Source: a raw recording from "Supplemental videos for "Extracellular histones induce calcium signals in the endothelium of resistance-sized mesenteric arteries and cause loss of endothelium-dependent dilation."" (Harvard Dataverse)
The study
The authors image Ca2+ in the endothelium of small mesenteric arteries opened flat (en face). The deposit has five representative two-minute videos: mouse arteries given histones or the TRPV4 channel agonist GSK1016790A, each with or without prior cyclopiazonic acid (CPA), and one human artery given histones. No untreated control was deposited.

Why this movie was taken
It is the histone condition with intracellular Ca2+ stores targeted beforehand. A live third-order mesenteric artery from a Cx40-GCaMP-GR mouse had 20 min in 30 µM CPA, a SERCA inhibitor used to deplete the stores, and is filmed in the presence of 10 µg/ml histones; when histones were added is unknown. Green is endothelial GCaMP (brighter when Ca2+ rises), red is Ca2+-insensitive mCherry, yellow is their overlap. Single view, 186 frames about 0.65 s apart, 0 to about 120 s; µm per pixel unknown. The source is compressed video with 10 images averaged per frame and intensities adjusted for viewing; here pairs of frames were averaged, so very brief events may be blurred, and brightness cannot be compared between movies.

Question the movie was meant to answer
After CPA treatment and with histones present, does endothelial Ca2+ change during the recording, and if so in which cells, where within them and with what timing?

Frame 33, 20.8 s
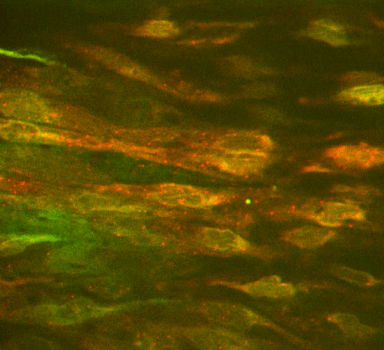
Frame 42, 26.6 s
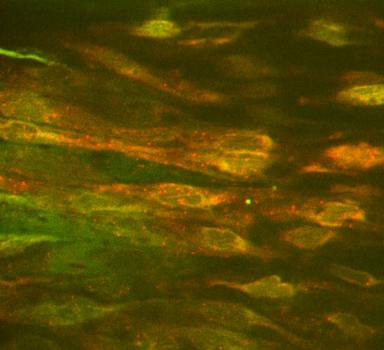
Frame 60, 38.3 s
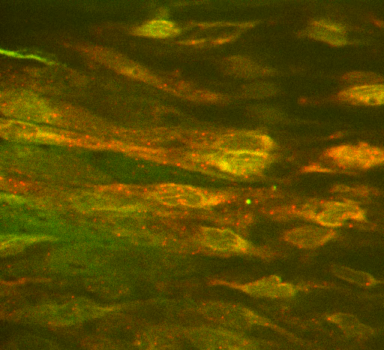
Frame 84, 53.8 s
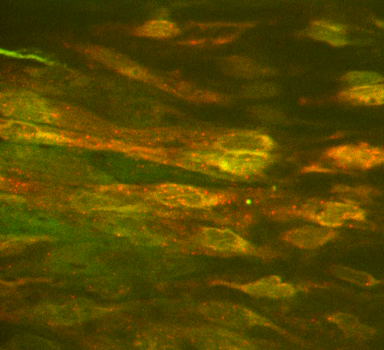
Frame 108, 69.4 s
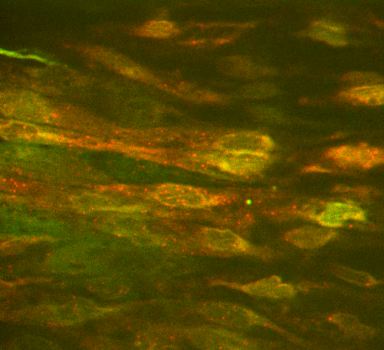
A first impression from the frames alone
One process appears to fire twice in opposite directions. Frames: at 19.5-22 s GCaMP is strongest at the inward tip and reaches the thick end later. At 90.2 s the thick end is bright while the taper is still mCherry-dominated, and the tip fills by about 93 s. Inference: one cell may have at least two separate Ca2+ source regions, or be fed from a different neighbour each time. A fixed single hotspot would not predict this. Caveats: thin cytoplasm overlaps the tip, and the cell continues out of view.

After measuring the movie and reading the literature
Calcium crosses one endothelial process both ways
In a mouse artery given a store-blocking drug and histones, one slender structure in the vessel lining lit up with calcium twice about 70 seconds apart, first from its tip towards its thick end and then the other way, but why the direction changed was not tested.

Not run, because a recording cannot give them: a border stain, a coupling blocker, channel maps and a wider field. The cause of the reversal is therefore untested.

What is seen is solid. One tapered, mCherry-rich process had two clear events in 120 s, and the two ran in opposite directions. Near 20 s the tip led and the thick end followed about 2.5 frames (1.6 s) later; near 90 s the thick end led and the tip followed about 3.4 frames (2.2 s) later. Signs stay opposite at three rise thresholds and after further averaging over 2-4 frames. mCherry is nearly flat, drift is at most a quarter pixel, and no frames are repeated or spliced. Averaging is therefore not the source; compression was not tested against raw data, and cropping hides only where the second event began.

The tip signal is not simply the overlapping thin cell: it is a ridge on the mCherry ridge, matches the second event's pattern, and survives subtraction of neighbouring cytoplasm. A folded border there is not excluded, and that strip and thick body are one cell is unproven.

Event 1 is part of an expanding front that includes the thin cytoplasm. Rows closest to the tip lead it by 0.16-0.79 frame, but rows further away mostly lag, so the front began close to the tip and may or may not have been fed from the thin cell. Event 2 leaves the thin cytoplasm just above almost unchanged and starts at the image edge with no visible feeder. Feeding from different neighbours (about 55%) and two sources in one cell (about 35%) both remain.

Repetition is weaker than I first stated. GSK101 gives one spindle cell with opposite orders over 6 of 8 bins; with all 8 bins the first slope was not significant. Histones give one left-edge cell with opposite orders over x 16-48, but its first event was local and started inside the cell. CPA+GSK101 gave no clean reversal, only two hotspots in an apparent single cell. In the patch scan, same-direction pairs outnumbered opposite ones in all three other movies. Reversal can happen without CPA, or with GSK101 in place of histones; how often is unknown, and these data do not show that cells in general lack a preferred start site.

In print, mesenteric endothelial waves already cross cell borders and local events start at either end of one cell (PMC6692577). What is left as new is one process that reversed after CPA with histones. The source paper could not be opened. This is a real but ordinary observation.

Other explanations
(a) Two intrinsic source regions in one cell, no feeding: about 35% for this pair. For: event 2 starts at the thick end with no visible feeder, the histone-movie cell starts event 1 inside itself, and CPA+GSK101 shows two hotspots in one apparent cell. Against: event 1 is a multicellular front. (b) The first tip signal belongs to the overlapping thin cell: about 7%. Against: ridge position, pixel pattern and background subtraction. A folded border exactly on the ridge is not excluded without a border stain. (c) Strip and thick body are different cells: about 10%. The strip alone reverses over x 0-60, but 'one cell' is unproven. (d) Event 2 is the right-hand cell's wave continuing: unlikely. That cell rises at 136.5, the zones between at 141.3 and 142.5, after the thick end at 139.5; a hidden path or plane is possible. (e) Chance with a mostly fixed direction: 2 events in one process cannot give a rate, and same-direction pairs were commoner in the other movies. (f) Drift, averaging or compression: about 1%.

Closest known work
Nearest: PMC6692577 (opened in passages), mesenteric artery endothelium with the TRPV4 agonist GSK1016790A. Waves move within and between cells and cross borders at the same velocity; a supplementary legend reports local events starting at either end of one cell; CPA lowered but did not abolish waves (8.6 to 3.6 um/s). Same: several start sites per cell, entry from neighbours, residual waves in CPA. Different: the end-initiated events stayed local, histones were not used, and the passages read do not report a wave reversing along one process. Left as new: one example of reversal along a process after CPA with histones. PMC12243451 (opened in passages): regenerative cell-to-cell IP3-evoked waves; no reversal in the passages read. PMC10952239 (opened in passages): PAR2-evoked multicellular waves; no per-cell direction there. PMC9328419 (opened): abstract describes intercellular waves; nothing on direction found. Fixed initiation loci at caveolin-rich edges were recalled from memory; the search did not find that paper, so it is only a lead.

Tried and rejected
Against or limiting: (1) Patch-direction scan (first attempt crashed), opposite/same pairs (cosine < -0.5 / > 0.5): main 4/2 of 14, histones 59/171 of 311, GSK101 298/418 of 929, CPA+GSK101 12/24 of 55. Same direction is commoner in 3 of 4 movies. Patches overlap and mix cells, so these are not cell counts. On the target process the scan gave -0.87 and -0.74 in the upper patches, 0.01 and 0.04 in patches at y 234, and +0.61 and +0.84 in patches below it. (2) Event-level onset correlation was near zero for the event pair containing both events, -0.05, because each event merges many cells. (3) In the histone movie, the candidates at (90,144) and (162,180) mixed different cells; the left-edge cell's slope over all bins was not significant, +0.11 [-0.08,0.66], before restriction to the shared stretch. (4) GSK101 spindle: first slope not significant over all 8 bins. First run failed. (5) Another repeat-firing structure in the main movie (x 206-262) gave rises too small or undefined to order in my profile, so no second main-movie case was obtained. (6) My earlier draft called the other-movie cases whole-process reversals; withdrawn. um/s not given, as pixel size is unknown.

